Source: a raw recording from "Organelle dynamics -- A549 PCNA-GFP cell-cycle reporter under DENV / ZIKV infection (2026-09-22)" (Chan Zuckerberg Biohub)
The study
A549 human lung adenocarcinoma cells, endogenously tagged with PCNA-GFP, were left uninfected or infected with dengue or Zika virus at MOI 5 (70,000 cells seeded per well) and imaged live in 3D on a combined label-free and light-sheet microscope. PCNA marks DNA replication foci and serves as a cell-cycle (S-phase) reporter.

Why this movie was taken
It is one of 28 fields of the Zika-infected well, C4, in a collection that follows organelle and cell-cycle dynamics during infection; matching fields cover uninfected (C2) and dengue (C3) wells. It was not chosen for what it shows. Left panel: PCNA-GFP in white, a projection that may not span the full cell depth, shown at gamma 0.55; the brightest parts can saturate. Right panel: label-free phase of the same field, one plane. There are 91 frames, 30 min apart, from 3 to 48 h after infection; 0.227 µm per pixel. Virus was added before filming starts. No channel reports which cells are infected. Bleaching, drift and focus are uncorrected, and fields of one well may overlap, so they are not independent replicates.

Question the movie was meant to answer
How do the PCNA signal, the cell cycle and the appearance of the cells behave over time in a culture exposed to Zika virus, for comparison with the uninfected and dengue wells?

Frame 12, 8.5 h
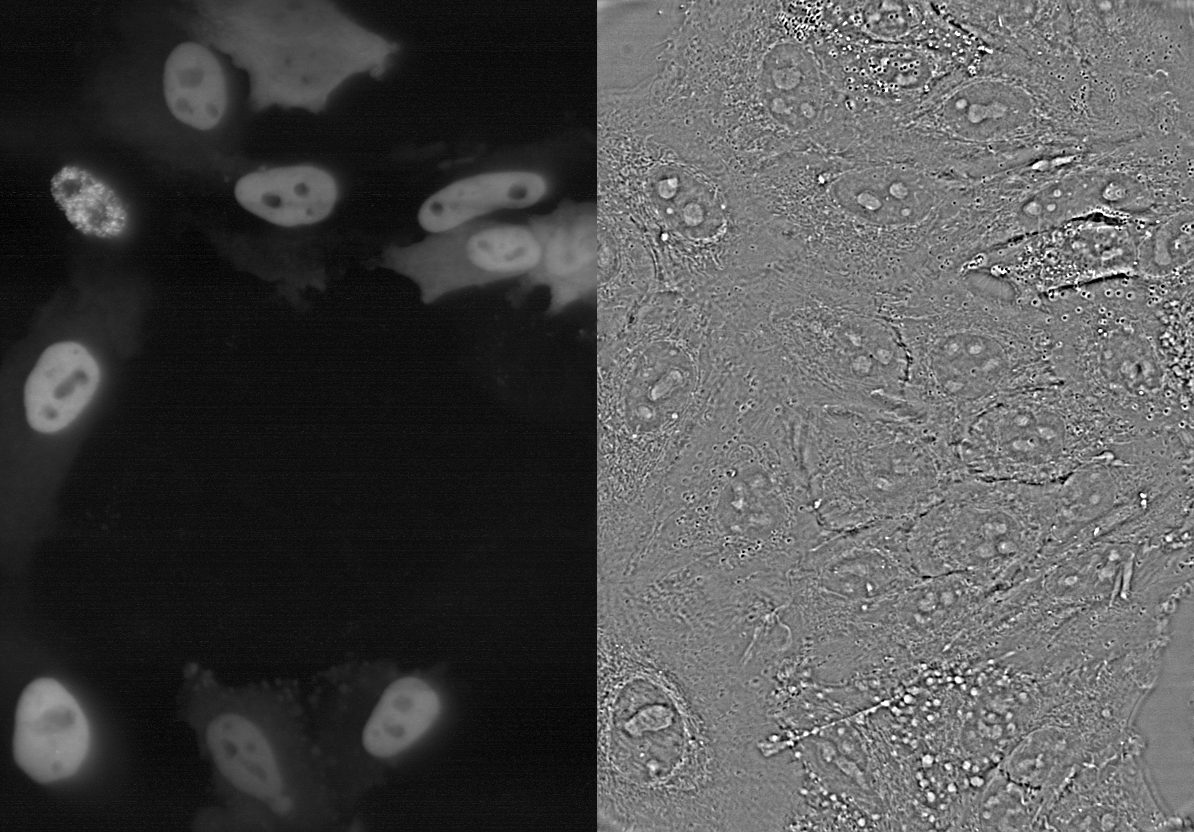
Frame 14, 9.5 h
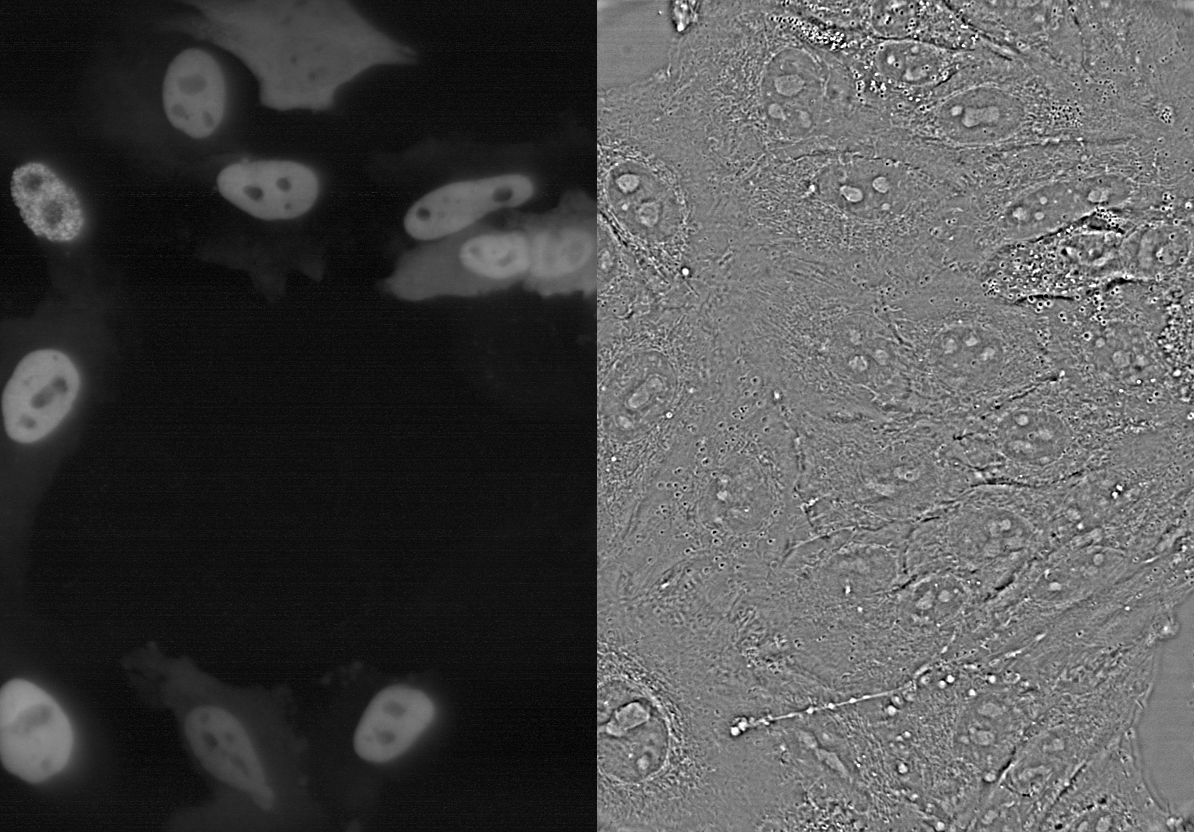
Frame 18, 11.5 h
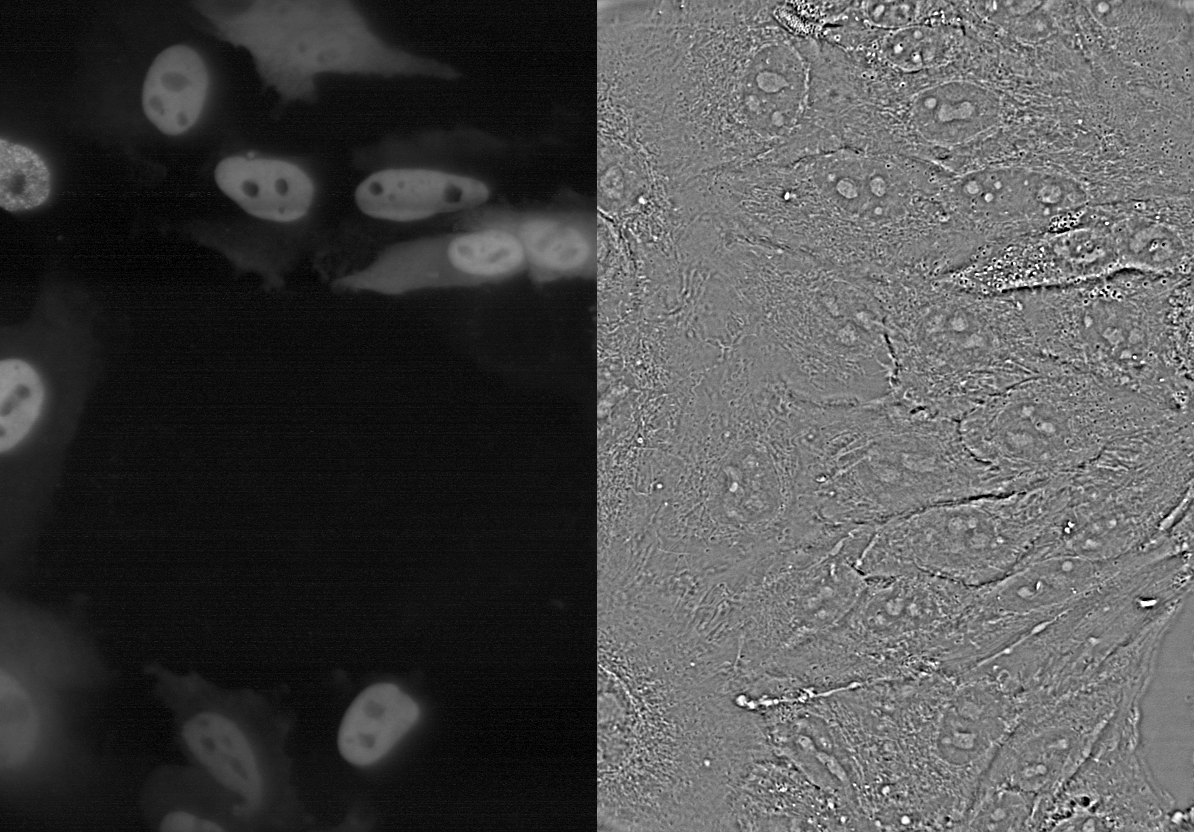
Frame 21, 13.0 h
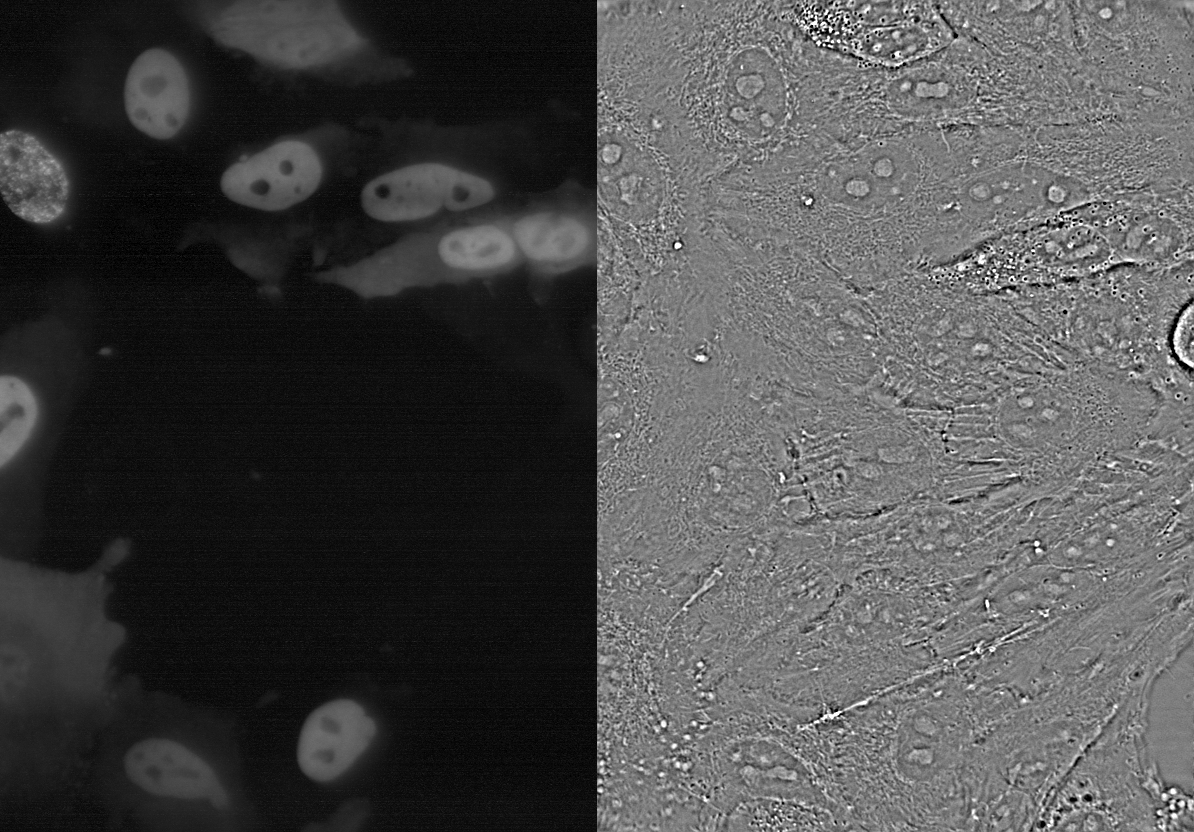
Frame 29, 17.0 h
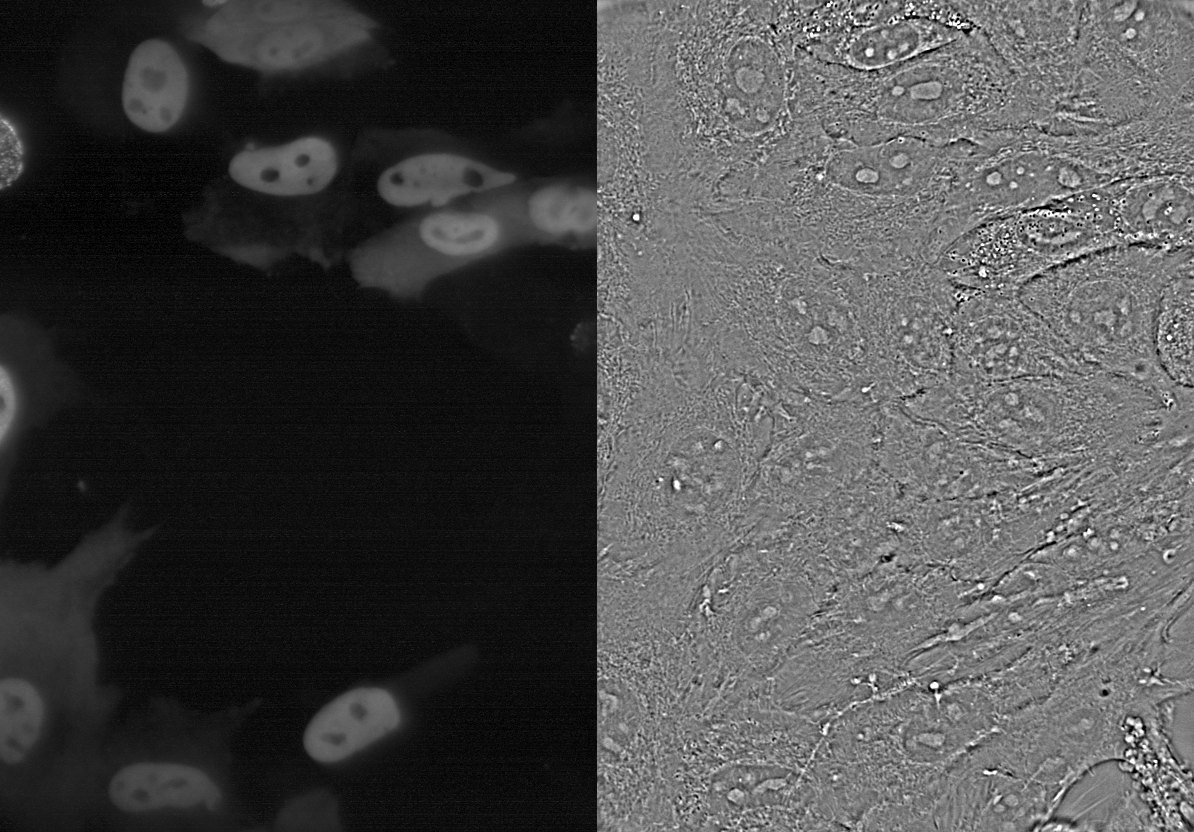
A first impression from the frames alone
Apparent G2 shortens with time after exposure, and the later mitoses have worse outcomes. Seen, using note timings: the gap from loss of the last foci to release of PCNA or rounding is about 3.5 h (8 to 11.5 h), at most 2.5 h (20 to 22.5 h), about 1-1.5 h (27.5 to 28.5-29 h) and about 1 h (37.5 to 38.5 h). Outcomes worsen in the same order: the first cell respreads and lives about 17 h, the second gives two dim daughters lost within about 7-11 h, the third leaves a small lobed nucleus, and the fourth gives daughters that never respread. Inference: cells may enter mitosis with a weakened G2 checkpoint or incompletely finished DNA. The main artefact is detection, since late foci stay visible longer in the brightest nucleus and so shorten apparent G2. Four cells cannot establish a trend.

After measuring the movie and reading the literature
G2 shortening in four cells does not replicate
Four cells in one Zika-exposed field waited progressively less time between finishing DNA replication and dividing, but ten more dividing cells in two other fields of the same well showed no such shortening over time, so the order is most likely chance.

The test this claim most needs came out against it: ten more dividing cells from two other fields of the Zika well do not show G2 shortening with time. The tests of cause, staining for DNA damage, CDK1 state and infection, cannot be run on these movies.

When DNA replication ends, PCNA foci disappear and the nucleus becomes smooth; at nuclear envelope breakdown PCNA floods the cell. The interval is G2. In the main field the first reader's timings hold in 4 of 4 cells: 3.5, 2.5, 1.0-1.5 and 1.0 h, for mitoses at 11.5, 22.5, about 28.5 and 38.5 h. A brightness-normalised index and a threefold range of thresholds barely change them, although three of these cells are cut by the frame edge.

The fate ranking is partly wrong. The third cell respread and was still present at least 19 h later, outlasting the first (about 17-18 h) and the second's daughters (8-12 h). Only the fourth failed to respread.

Across all 14 scored cells in the Zika well, G2 and release time are unrelated (rho +0.12, p=0.69); in the ten new cells the sign is reversed (+0.55, p=0.10). The fitted slope is +0.13 h per 10 h, interval -0.53 to +0.75, so a decline as steep as the main field's (-1.0) is excluded but a weak one is not. A 1.0 h G2 occurred at 8.5 h; a 4.5 h G2 preceded a mitosis at 39.5-41 h whose daughters survived to the end. Early mitoses also had dying daughters.

Fourteen uninfected G2 phases in three fields range from 1.0 to 10 h, with no significant trend. One measurement does go against a plain "nothing here": G2 was 1.5 h or less in 7 of 14 Zika-well cells but 1 of 14 uninfected (p=0.03, cutoff chosen afterwards), with medians 1.75 and 2.75 h (p=0.06). It is not progressive, falls to p=0.18 in uncut cells and p=0.53 when cells that never divided are included. One well per condition cannot separate virus from well.

The nearest paper opened, PMC9093132, reports unscheduled mitosis and failed checkpoint signalling in Zika-infected neural progenitors, so the proposed mechanism is not new. The record has no paper.

Seen: the four timings, and no trend in 14 cells. Inferred: that the four-cell order is chance. Untested: checkpoint state, DNA damage and which cells are infected.

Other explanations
1. Progressive weakening of the G2 checkpoint by Zika (about 5%). For: order in one field; checkpoint failure published in neural progenitors (PMC9093132). Against: no trend in 14 cells; early 1.0 h and late 4.5 h G2. Required gamma-H2AX/53BP1, phospho-CDK1 and infection staining cannot be run here.

2. Detection artefact from bright nuclei (about 3%). For: D is brightest. Against: normalised index and threshold sweep; no correlation with brightness (Zika rho -0.04, uninfected -0.32, neither significant).

3. A non-progressive shift to short G2 in the Zika well (about 25%, a separate claim that can hold together with chance order). For: 7 of 14 vs 1 of 14 at 1.5 h or less (p=0.03, post hoc); median 1.75 vs 2.75 h, p=0.06. Against: uncut cells only, 7 vs 10, p=0.18; adding two undivided Zika cells (4c, 4f) and one uninfected (6g) as censored gives p=0.53; fields differ within both wells (Zika medians 1.0, 1.75, 2.0; uninfected 2.5, 3.0, 6.5 h); one well each, so well or density effects are not separated from virus.

4. Late deaths as general cytopathic effect or exposure time (plausible, about 60%, for D's fate only). Interphase cells also die (4c, 4l). Not tested, since infection is unmarked.

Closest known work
PMC9093132 (opened, passages), the nearest: Zika in human induced neural progenitors activates cytoplasmic cyclin A/CDK1, fails to activate Chk1/Chk2, and causes unscheduled mitotic entry with multilobular nuclei. Same: the mechanism the first reader proposed, and lobed nuclei after mitosis. Different: cell type; the passages read describe staining and blots, with no per-cell G2 duration seen. What would be left as new, a G2 that shortens progressively with time in A549, is not supported here.

PMC5464964 (opened, passages): endogenously tagged PCNA; loss of granularity marks S/G2 and PCNA release marks mitosis. Same measurement; no virus.

PMC5180086 (abstract only): Zika causes mitosis abnormalities and apoptosis in neural progenitors.

PMC6039720 (abstract only): DNA replication restricts CDK1/PLK1 and sets mitotic timing.

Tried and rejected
- Brightness-biased focus detection: rejected by normalised index and threshold sweep.
- Projection or display: a partial-depth projection could hide the last out-of-plane foci and make S phase seem to end early, lengthening G2; 30 min sampling gives ±0.5 h. Either could perturb single values, but neither obviously produces an order in time, and the large drop of the index (for example 0.38 to 0.05 in A) is not gamma or noise. Focus depth was not measured. Edge cropping affects A, B and C; excluding all edge-cut cells still gives no trend.
- Double counting: no two scored cells in different C4 fields share both foci-loss and release frames. Overlap itself was not measured.
- Automatic release calls fail at edges; 4a, C, 5f, 6f, 7c and 7d rely on the crops, and 7d is 2.5-3.0 h.
- 4i (foci fade, return, leaves the frame) not scored. 4f dims without visible mitosis; censored.
- A general Zika-vs-control G2 difference: left open, not accepted.
- Earlier wording that uninfected cells vary "just as widely" was narrowed: their range is wider, but short values are rarer (1 of 14).

